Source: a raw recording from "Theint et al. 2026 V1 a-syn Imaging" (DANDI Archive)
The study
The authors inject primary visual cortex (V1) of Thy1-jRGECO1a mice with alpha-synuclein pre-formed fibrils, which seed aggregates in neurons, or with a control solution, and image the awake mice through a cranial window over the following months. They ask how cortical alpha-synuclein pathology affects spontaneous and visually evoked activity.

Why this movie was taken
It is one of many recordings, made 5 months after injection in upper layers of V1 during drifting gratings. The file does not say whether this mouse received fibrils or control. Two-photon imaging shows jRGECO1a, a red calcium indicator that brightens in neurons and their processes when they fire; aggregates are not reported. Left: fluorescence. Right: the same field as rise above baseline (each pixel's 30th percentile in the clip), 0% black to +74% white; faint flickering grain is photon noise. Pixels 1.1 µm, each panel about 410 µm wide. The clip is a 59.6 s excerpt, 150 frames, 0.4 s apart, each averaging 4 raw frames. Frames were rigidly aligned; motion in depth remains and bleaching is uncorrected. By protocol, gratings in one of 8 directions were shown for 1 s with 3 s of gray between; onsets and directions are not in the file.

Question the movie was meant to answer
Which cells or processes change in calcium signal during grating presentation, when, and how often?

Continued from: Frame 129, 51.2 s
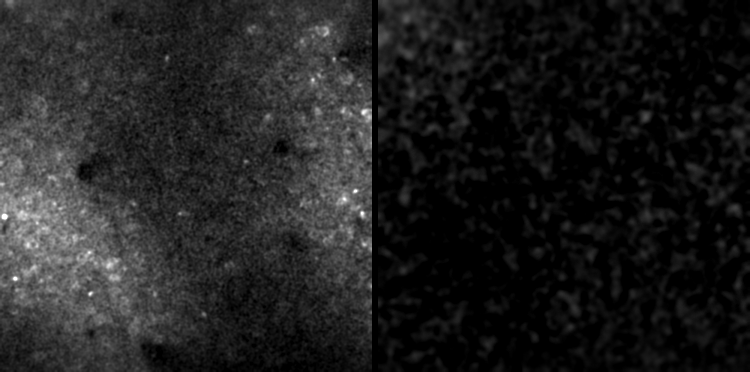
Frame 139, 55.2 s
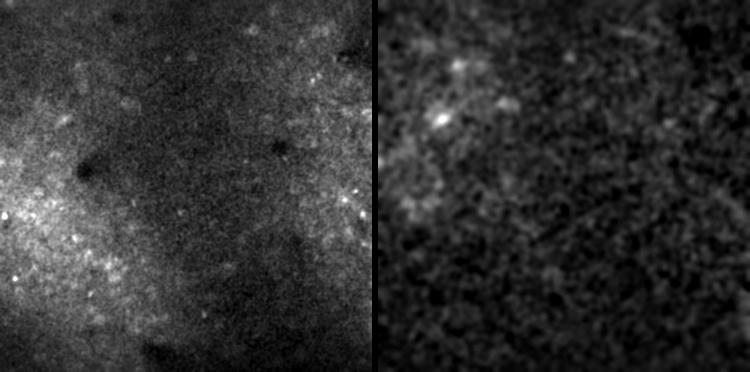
V1 gives one more response to a probable grating, then fires in two successive local groups. The lower right-edge neuron switches on at 51.6 s, on its 4 s schedule, and is strongest at 52.4 s, which fits continued spiking. The cell below it is active at 52.0–52.4 s, 32 s after its 20.0 s response. Eight directions at 4 s each make 32 s, so a direction-tuned cell under a repeating order would do this, but that remains a guess. A site at the inner edge of the left neuropil is also raised.

At 53.2 s all are silent and the haze lies about 13% below its usual level. Somata and puncta stay sharp, and the steady puncta keep their contrast, which a loss of brightness in the recording would have reduced. This is probably another real fall in neuropil calcium after the grating.

By 54.0 s four left neuropil sites are active, including two beside the left vessel, probably through shared input. At 54.4 s the upper of these two is brighter, its partner persists, the other two have faded, and the upper right-edge neuron flares.

By 55.2 s all have faded and three upper-left sites have taken over. The surrounding tissue rises diffusely there, perhaps from neuropil input, but puncta blur slightly in the upper field, so depth movement may add to it.

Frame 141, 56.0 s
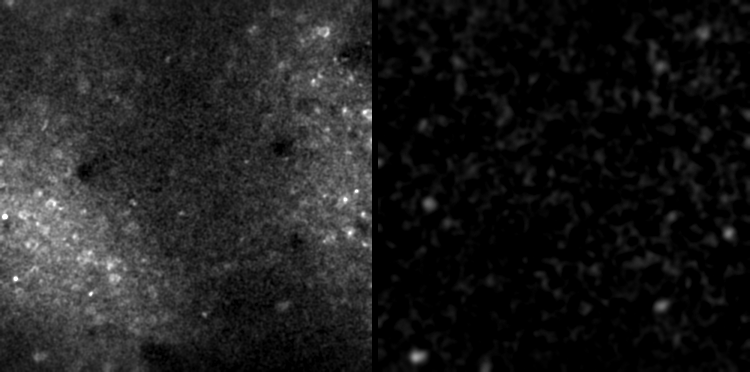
V1 activity passes from the upper-left group to the right-edge neuron and scattered cells in the lower tissue, while the surrounding neuropil falls quiet. The three upper-left sites lose most of their signal by 55.6 s and are near baseline at 56.0 s, as expected when calcium clears after brief bursts.

The right-edge neuron takes over at 55.6 s, once more 4.0 s after its last onset, alongside a lower-right soma and a lower-central site. By 56.0 s the lower-central site has gone and the other two are dimmer. A lower-left soma, only weakly raised at 55.6 s, brightens further, and a left neuropil soma joins. Their calcium rises while the field darkens, which favours their own spiking over a shared brightness change.

The upper-left diffuse rise collapses within 0.4 s as puncta sharpen slightly, so depth movement may have contributed. Upper-right ring-like somata are well resolved at 56.0 s yet barely raised, so they are probably quiet. The haze is already sinking at this point of the cycle while puncta keep their contrast, as in earlier post-grating lulls.

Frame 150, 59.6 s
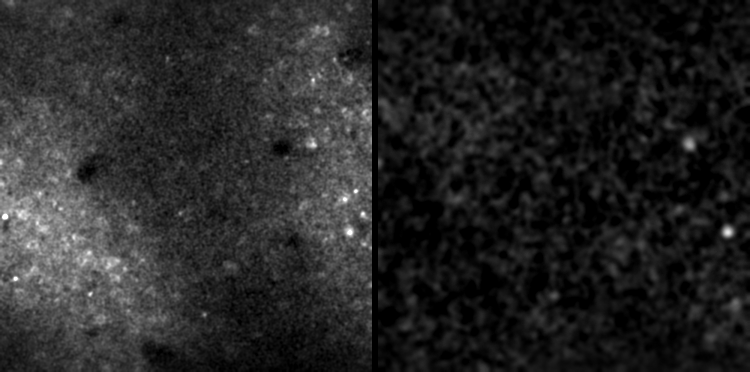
V1 neurons fire in two more staggered groups before the clip ends with another probable grating response. At 56.8 s a ring-like left neuropil soma and an upper-left soma brighten. The first is mostly faded by 57.2 s, while the second persists and a cell near the left vessel joins. The ring-like upper-right cell, already weakly raised, flares at 57.2 s and is dimmer at 57.6 s, which fits a short burst followed by calcium clearing.

Sites in the left neuropil and above the right-hand vessel are active at 58.4 s. The tissue then rises almost evenly by 59.2 s, with slight blurring at upper left, so depth movement may add a little. At 59.6 s it dims, yet the right-edge neuron flares, completing fifteen onsets 4.0 s apart from 3.6 s without a miss. The cell beside the right-hand vessel, rising since 58.8 s, is bright too.

Over the minute, V1 combines a few sites, mostly in the lower right, that follow the gratings' period with many others that fire sparsely and irregularly. The rhythm makes visual drive very likely for the first set, although exact grating times and directions, and any effect of alpha-synuclein, remain unknown.

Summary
In V1, visual and local inputs make selected excitatory neurons spike. Calcium enters, jRGECO1a brightens, and in Thy1-jRGECO1a mice the signal halves within about 0.11–0.18 s (PMC6181368), so sites bright for several frames probably kept firing. Two patterns overlap here. First, a right-edge neuron switched on every 4.0 s, at 3.6, 7.6, 11.6 s and so on to 59.6 s, fifteen times without a miss, each full response lasting about 1.2 s. At least six other sites share the 4 s rhythm, mostly more weakly, and they cluster in the lower right. This matches gratings of 1 s every 4 s. Second, most other neurons fired sparsely and irregularly, often in the gray between, as in the groups at 14.4, 22.8, 46.0 and 54.0 s. The hazy neuropil also followed the cycle: it tended to peak just before the right-edge onset and to be lowest 0.8–1.6 s after it, on average about 10% lower. Deep lulls at 16.8, 20.8, 24.8, 36.8, 40.8, 44.8–45.2 and 53.2 s fit this. Steady puncta kept their contrast in them, so neuropil calcium probably fell. Depth movement clearly affects 2.8, 8.4, 28.8–29.2 and 43.2–43.6 s, but few other rises.

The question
The movie answers it better than its missing stimulus file suggests. The right-edge neuron responds in every cycle, and weaker sites at lower right, at the lower edge and in the left neuropil follow the same rhythm. In a black-screen clip of the same mouse no site shows a 4 s rhythm, whereas two other grating clips do. Onsets therefore probably lie near 3.6 s plus multiples of 4 s, give or take a frame; directions stay unknown. Some cells respond in only some cycles: the cell below the right-edge neuron is raised at 8.0–8.4, 20.0–20.4, 40.0–40.4 and 52.0–52.4 s, as a direction-tuned cell might be. Others show no clear lock. The cell beside the right-hand vessel fires strongly at 0.8, 1.6–2.0, 4.8, 37.6–38.0 and 45.6–46.0 s, and more weakly at 27.6–28.0, 47.6 and 59.6 s; the upper-left neuron fires at 22.8–23.2 and 46.0–46.8 s. Treatment is unknown, so no alpha-synuclein effect can be assigned.

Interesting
1. One right-edge neuron follows all fifteen cycles, so if gratings drive it, it responds to every direction shown. Highly confident in the rhythm, fairly confident in the cause. It could be broadly tuned, or respond to the luminance or contrast change itself. Align its trace to recorded onsets and directions, and test uniform flashes.

2. Neuropil calcium falls around the end of each probable grating and climbs again in gray. Confident in the pattern, unsure of the cause: recruited inhibition could quench spontaneous activity, the climb could be anticipation, or arousal could follow the cycle. Randomise the gray interval, track pupil and running, and add a calcium-insensitive fluorophore.

3. Grating-locked sites cluster at lower right, while cells elsewhere fire mainly off the rhythm. Moderate confidence. The stimulus may cover only the part of visual space mapped there, or local health or injected pathology could differ. Map receptive fields across the window and compare with aggregate staining.

